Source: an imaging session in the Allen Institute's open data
# Cells that fire between the pictures: a suppressed minority in upper layer 2/3 of mouse visual cortex

Most neurons carrying a calcium indicator look like rings under the microscope, because the indicator stays out of the nucleus. In the primary visual cortex of this mouse, 26 cells about 140 µm below the surface looked instead like solid discs. Their appearance predicted their behaviour. Every one was less active during a drifting grating than in front of a blank grey screen, typically by almost four fifths. Most grew busier when the mouse was alert and wide-eyed, while their ring-shaped neighbours grew quieter.

That profile is best known from one class of inhibitory interneuron, yet the mouse was bred to label excitatory cells. The discs could be an unusual excitatory type, stray interneurons, or ordinary cells altered by too much indicator. Whatever they are, they show in extreme form something that runs through this whole population. Nearly as many ring-shaped cells lost activity during gratings as gained it, and the balance depended on depth, drift rate and the animal's state.

## The circuit and the experiment

Layer 2/3 of primary visual cortex (V1) receives visual signals from layer 4 and sends its output to other cortical areas. Its excitatory cells fire sparsely under strong local inhibition. Interneurons containing somatostatin inhibit them, especially during large, high-contrast stimuli. Interneurons containing vasoactive intestinal peptide (VIP) inhibit the somatostatin cells and are inhibited in return. Feedback and neuromodulators also reach this layer, so its activity reflects the animal's state as well as the scene.

The mouse was a 20-week-old female expressing the indicator GCaMP6f in upper-layer excitatory neurons of the Cux2 lineage. She was head-fixed on a running disc and had no task. Four sites in V1 were imaged together for 68 minutes, about 11 times a second, each at an upper depth (134–146 µm) and a lower one (230–246 µm).

Ten minutes of small grating patches came first, to map receptive fields. Then came 1,500 full-screen gratings at 80% contrast, each lasting one second and followed by 1.25 s of grey. There were 100 kinds, combining four orientations, five stripe widths and five drift rates from 1 to 15 Hz. The logged stimulus times ran about one second late, as both the neurons and the pupil showed. Times here allow for this, and absolute latencies are approximate.

Of 656 cell bodies, 509 produced clear calcium events. "Activity" means the summed size of these events, which probably reflect bursts more than single spikes. Group averages count quiet and busy cells equally, and the "grey level" is the end of the gap between gratings. "Filled" cells had a centre more than 10% brighter than their rim, and the rest are called "ring" cells. The ring cells were conventional: 55% distinguished among the gratings and 24% had a detectable receptive field, with the four sites covering different parts of the screen. Measurements below come from this one session. Other work is named, and mechanisms are proposals.

## 1. Gratings shut down the upper filled cells

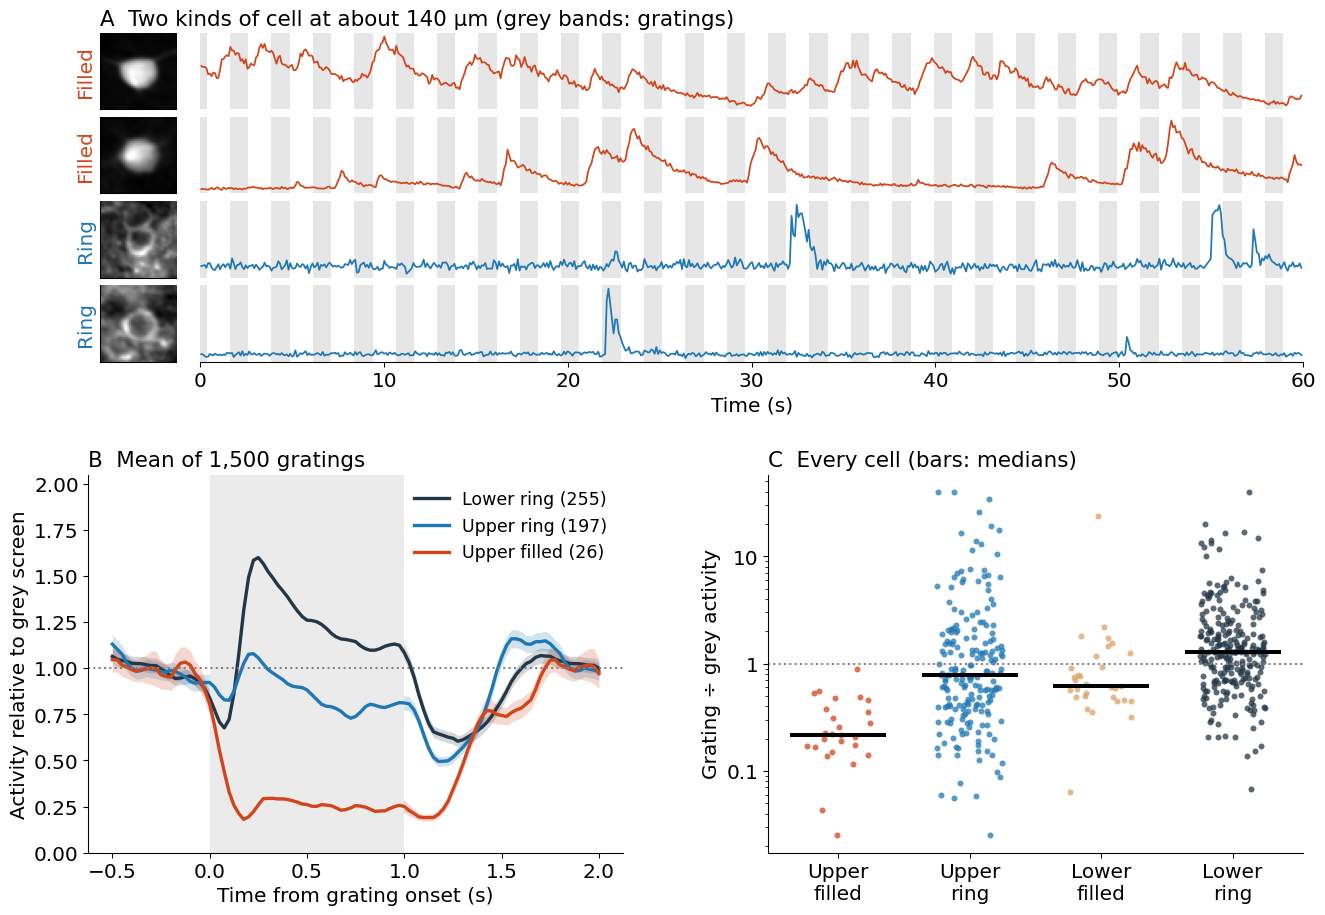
Filled cells made up 26 of the 223 active cells at the upper depth and occurred at all four sites. They were brighter and larger than the ring cells around them, about 16 µm across against 13 µm. Their calcium signals lasted roughly four times as long, losing half their self-similarity in 0.84 s against 0.19 s. In panel A they rise in the grey gaps and decay through the gratings.

During a grating, the median upper filled cell fell to 22% of its grey-screen activity. All 26 fell, 23 of them significantly. The drop was complete within about 0.2 s and held for the whole stimulus (panel B). It was also indiscriminate. The group was below its grey level for virtually all 100 gratings, and only a minority of the cells distinguished among them. Stripe width mattered somewhat: the broadest stripes left about a tenth of the group's activity and the finest left 39%.

These cells did not need a grating to end in order to fire. They were active during the small patches, which left most of the screen grey. The typical cell also kept firing through the minute of grey that closed the session, and a few surged. They therefore seem to have an ongoing drive that large patterns interrupt.

The glow of surrounding tissue did not create the effect, since raw fluorescence also fell in 24 of the 26 cells. Nor is suppression a general property of strong signals: the 37 upper ring cells with the clearest signals typically doubled their activity during gratings. The 31 filled cells at the lower depth had similarly slow signals but kept a median 63% of their activity (panel C).

The likely mechanism is inhibition that pools over orientations and drift rates. Millman and colleagues (2020, eLife) found that high-contrast gratings drive somatostatin cells and suppress many VIP cells, whereas such suppression was rare in excitatory lines, including Cux2. The filled cells behave as if they were strong targets of that inhibition.

## 2. Alertness moves neighbouring cells in opposite directions

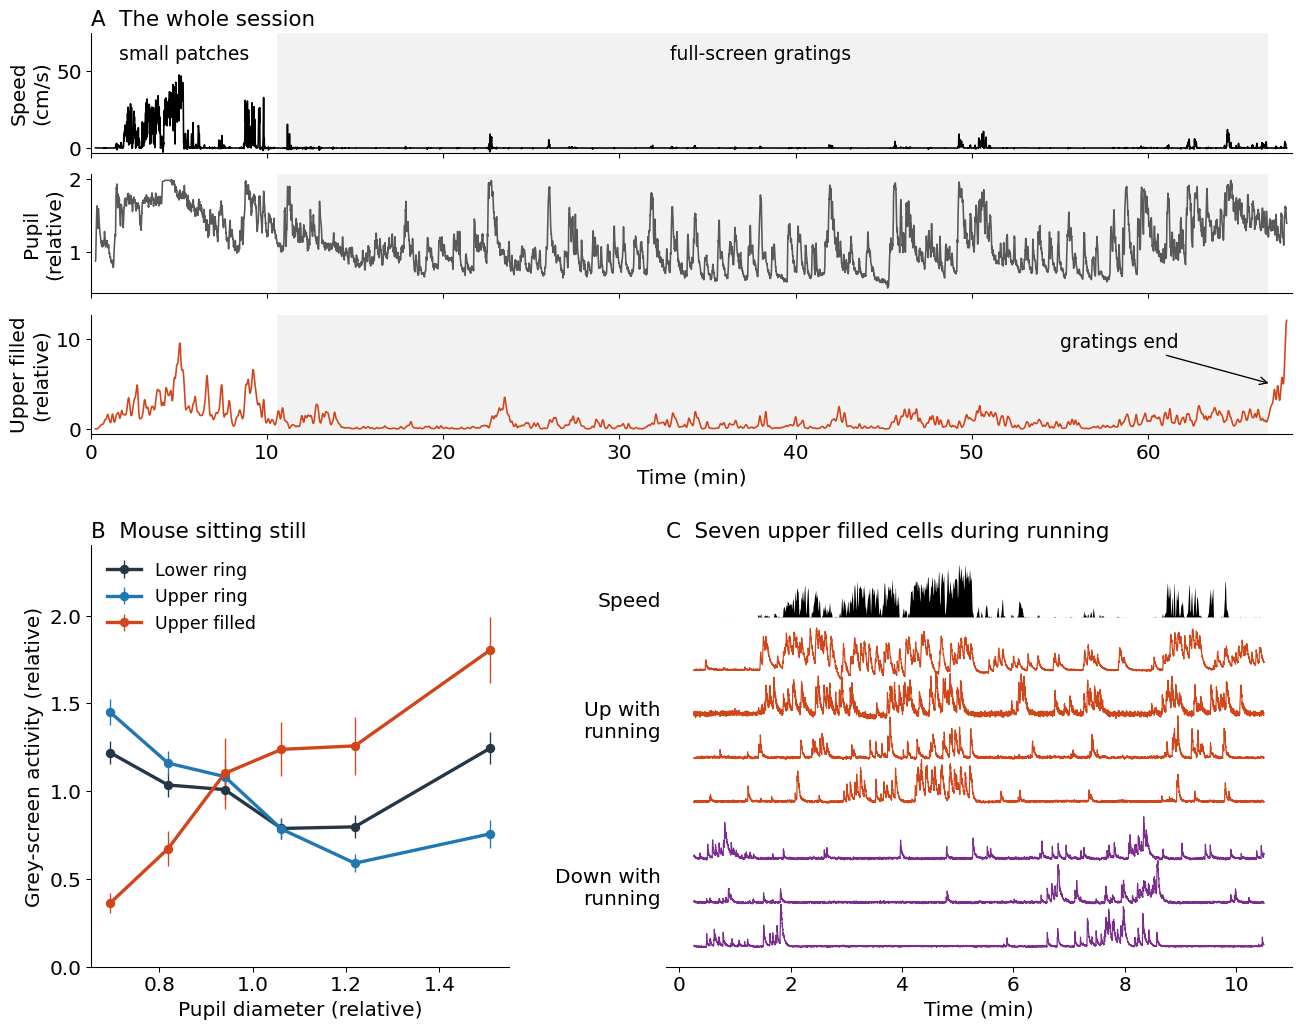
The mouse ran early in the session and then sat almost still, running for under 2% of the grating period. Her state kept changing nonetheless. Her pupil varied 2.5-fold in diameter, widening abruptly about once a minute and then slowly shrinking (panel A). When it was small, fluctuations of about 1–2 Hz in the surrounding mesh of axons and dendrites were nearly twice as large, and were more alike across the four sites. For much of the hour her eye was only about half as open as during the patches. All this suggests a drowsy mouse with a synchronised cortex.

With the mouse still and the screen grey, the median upper filled cell was about three times as active in the largest third of pupil sizes as in the smallest third. The median upper ring cell went the other way, to one third. About half of the filled cells rose significantly with pupil size and one fell. Among the 197 upper ring cells, 95 fell and 18 rose. Each trend was clear at three of the four sites. Lower ring cells together traced a shallow U, quietest at middling pupil sizes (panel B). Lower filled cells showed no consistent trend.

The two upper groups were not mirror images. Ring cells followed the pupil itself. Their correlation with it, −0.32, barely changed after allowing for elapsed time, eye position, eyelid opening and small movements. The filled cells' correlation dropped from 0.35 to 0.11. They tracked something slower, which also showed as a wide-open eye and a shifted gaze. At 44 abrupt dilations they actually dipped by about 40% for the first three seconds and showed no significant rise afterwards. Sustained wakefulness seemed to suit them better than sudden arousal, though a more open eye also changes what reaches the retina.

Upper filled cells also fluctuated together across the cortex, a few of them strongly. Pairs at different sites had a mean correlation of 0.073 from trial to trial, against 0.008 for upper ring cells. A sevenfold difference remained after allowing for stripe width, drift rate and measured behaviour.

A plausible reading is that two sources of drive trade places. In drowsiness, shared waves of excitation push many ring cells into occasional bursts. In wakefulness those waves fade, and a widespread input, perhaps neuromodulatory, sustains the filled cells.

## 3. Running splits the filled cells

The patch period supplied about four minutes of running, at a mean of 18 cm/s, and three minutes of rest for comparison. Running had no uniform effect on ring cells. The median cell's activity rose by only about a tenth. About one cell in ten increased significantly and somewhat fewer decreased, where chance would give 5% in total.

Half of the upper filled cells changed significantly, and they disagreed. Eight became at least three times as active, and five fell to less than a fifth of their resting activity (panel C above).

Two of the silenced cells are especially telling. In the still mouse they were about 5 and 14 times as active with a large pupil as with a small one. During running, when the pupil was larger still, they dropped to 2% and 4% of their resting activity. Their baseline brightness changed by 6% or less, so they had not simply moved out of focus. Movement need not be the cause, however. Even at rest their activity roughly halved when the pupil was as wide as in running, and they stayed quiet for about a minute after the longest run. They may simply favour moderate arousal.

The three most completely silenced cells, including these two, lay at three different sites. Yet through the following hour they were the most tightly linked of the upper filled cells, with correlations of 0.44 to 0.59. Cells excited by running had no such bond, averaging about 0.05. One guess is that the silenced cells share a long-range input that peaks in quiet wakefulness. The split rests on only a few bouts of running.

## 4. Gratings redistribute ring-cell activity, and fast ones reduce it

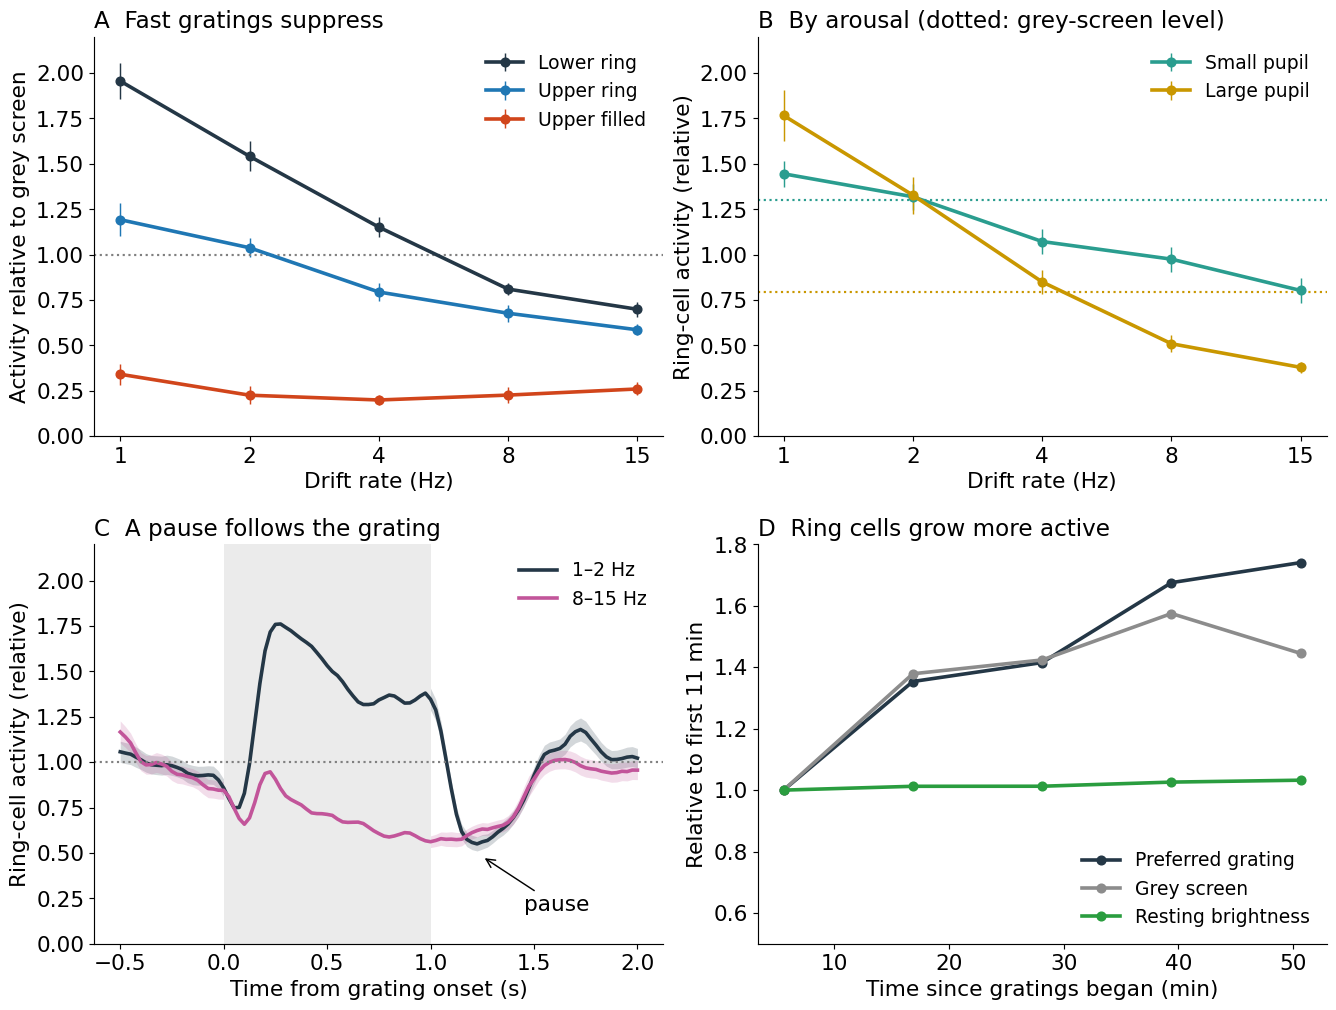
An average grating produced an event in about 3% of ring cells, only slightly more than an equal stretch of grey. What the stimulus mainly changed was which cells fired. A tuned cell's favourite grating raised its activity about twentyfold, though the median cell answered only 27% of those presentations. Together, the 452 ring cells identified which of the 100 gratings had appeared on 37% of held-out trials, and its orientation on 81%.

Drift rate set the sign of the average cell's response (panel A). Lower ring cells doubled their activity at 1 Hz but fell to 70% of the grey level at 15 Hz. Upper ring cells gained only 19% at 1 Hz and fell to 59% at 15 Hz. The losses weighed most on quiet cells. Summed over all ring cells, so that busy ones count for more, activity rose by 30% for the average grating and fell only to 82% at 15 Hz. The fastest gratings were still being encoded, since their orientation could be read on 62% of trials, against 25% by chance.

The two depths had almost the same share of tuned cells, 57% above and 54% below. They differed in suppression. Averaged over all gratings, 23% of upper ring cells were significantly suppressed, against 8% of lower ones. This gradient needs caution. It was nearly absent at one site and among cells with the strongest signals. Its direction agrees with O'Herron and colleagues (2020, eNeuro), who found that responses strengthen with depth in anaesthetised mice.

The probable mechanism is a mismatch between excitation and inhibition. If selective excitation weakens at high drift rates while broadly tuned inhibition persists, fast gratings will subtract more than they add.

## 5. Alertness strips away background and spares slow gratings

When the pupil of the still mouse was large, the average ring cell's activity during 8–15 Hz gratings was half its small-pupil value (ratio 0.51, 95% interval 0.42–0.60). Activity on grey fell nearly as much, to 0.61. Activity during 1–2 Hz gratings was spared, at 1.13 (0.97–1.29). The preference for slow over fast gratings thus steepened from 1.6-fold to 3.4-fold (panel B above), and it steepened at all four sites. The losses came mainly from cells with faint or rare events. The quarter with the clearest signals lost nothing on grey and only 14% during fast gratings.

In the drowsy mouse, even slow gratings barely lifted the average cell above its grey level. In the alert mouse they roughly doubled its activity. Yet the identity of the grating was read equally well in both states, on 38% of trials. Alertness made slow gratings stand out from the background without measurably improving the code overall.

The direction is unexpected given what is known of the input. Running enhances thalamic responses to high drift rates (Aydın and colleagues, 2018, Nature Communications). Quiet alertness here gave fast gratings no such advantage. The simplest explanation is that much of the activity during fast gratings was ongoing background, which alertness removed, while strongly driven cells kept firing.

## 6. Responses arrive in a repeatable order and end in a shared pause

Among 107 strongly responding ring cells, the calcium signal reached half its peak a median of 0.35 s after grating onset. The middle 80% of cells spanned 0.20 to 0.55 s, and their order repeated across separate trials (correlation 0.60). Upper cells led lower cells by about 60 ms, but their calcium signals were also faster.

A pause followed the gratings (panel C above). Between 0.15 and 0.35 s after the screen returned to grey, ring-cell activity stood at 58% of its level later in the gap. It recovered by about half a second. The pause appeared in 78% of ring cells and was clear in seven of the eight imaged planes.

It was not fatigue, being just as deep when the cell had produced no event. Activity reached about the same floor after slow gratings, where it dropped sharply, and fast ones, where the existing suppression simply continued.

That floor was also similar in both states. It was 47% of the later level with a small pupil and 76% with a large one, because the drowsy cortex went on to a higher background. Ring cells did recover 0.1–0.2 s later when the pupil was small. The upper filled cells took about 0.75 s to recover halfway with a small pupil, and about 0.3 s with a large one. Probably excitation stops promptly while inhibition lingers, and a drowsy network is slower to restart. Calcium signals cannot distinguish lingering inhibition from a brief lull in thalamic input.

## 7. Responses grow over the hour

Ring cells adapted only modestly to their preferred gratings. Activity late in the one-second presentation was roughly 80–95% of its early level, depending on the allowance made for the indicator's decay. A grating preceded by one of the same orientation and similar stripe width drew no smaller a response than usual (ratio 1.15, interval 0.99–1.34).

Over the hour, responses increased (panel D above). From the first third of the grating period to the last, responses to preferred gratings grew by 44%, with 128 tuned cells rising and 88 falling. Identification of the grating improved from 28% to 43% of trials. Mean activity during gratings rose in all eight planes.

Not all of this need reflect a change in the circuit. The eye was about 40% more open in the last third, and allowing for eyelid or pupil removed about a third of the growth. The focus also seems to have drifted. Resting brightness changed by only 3% overall, but the cells that dimmed most against their surroundings showed no growth, and those that brightened grew most. Cells of steady brightness still grew.

This is weak evidence for learning, because activity on grey also grew, by 31%, mostly early on. It may instead be a recovery, since ring cells in the still mouse lost about a third of their events between the patches and the first third of the gratings. One guess is that repeated full-screen stimulation lowered the network's excitability, which then crept back, although the eyelid drooped and reopened over the same period.

## What are the filled cells?

Three explanations remain open. They could be VIP-like interneurons labelled unintentionally. Suppression by strong gratings and a link to wakefulness both fit. Against this, the genetic design should restrict the indicator to excitatory cells, and VIP cells are known for being active during running, which excited eight of these but silenced five.

They could be ordinary excitatory cells harmed or altered by the indicator. Indicator in the nucleus is a recognised correlate of poor cell health after viral expression (Dana and colleagues, 2014, PLoS One), and overloading would explain the slow signals. The milder suppression of the lower filled cells suggests that filling and suppression are linked at both depths. Damage alone, however, does not readily explain cells that follow each grating within a fraction of a second and keep step with partners at other sites.

Finally, they could be a superficial excitatory type whose high ongoing activity, or high indicator expression, makes it prone to filling. Their appearance would then be a marker of their physiology and not its cause. Molecular identification would be needed to decide. What this session establishes is that about one in nine active cells at the upper depth, recognisable by eye, was most active when an awake mouse faced a nearly empty screen. A study that discarded filled cells, or counted only increases in activity, would miss them.

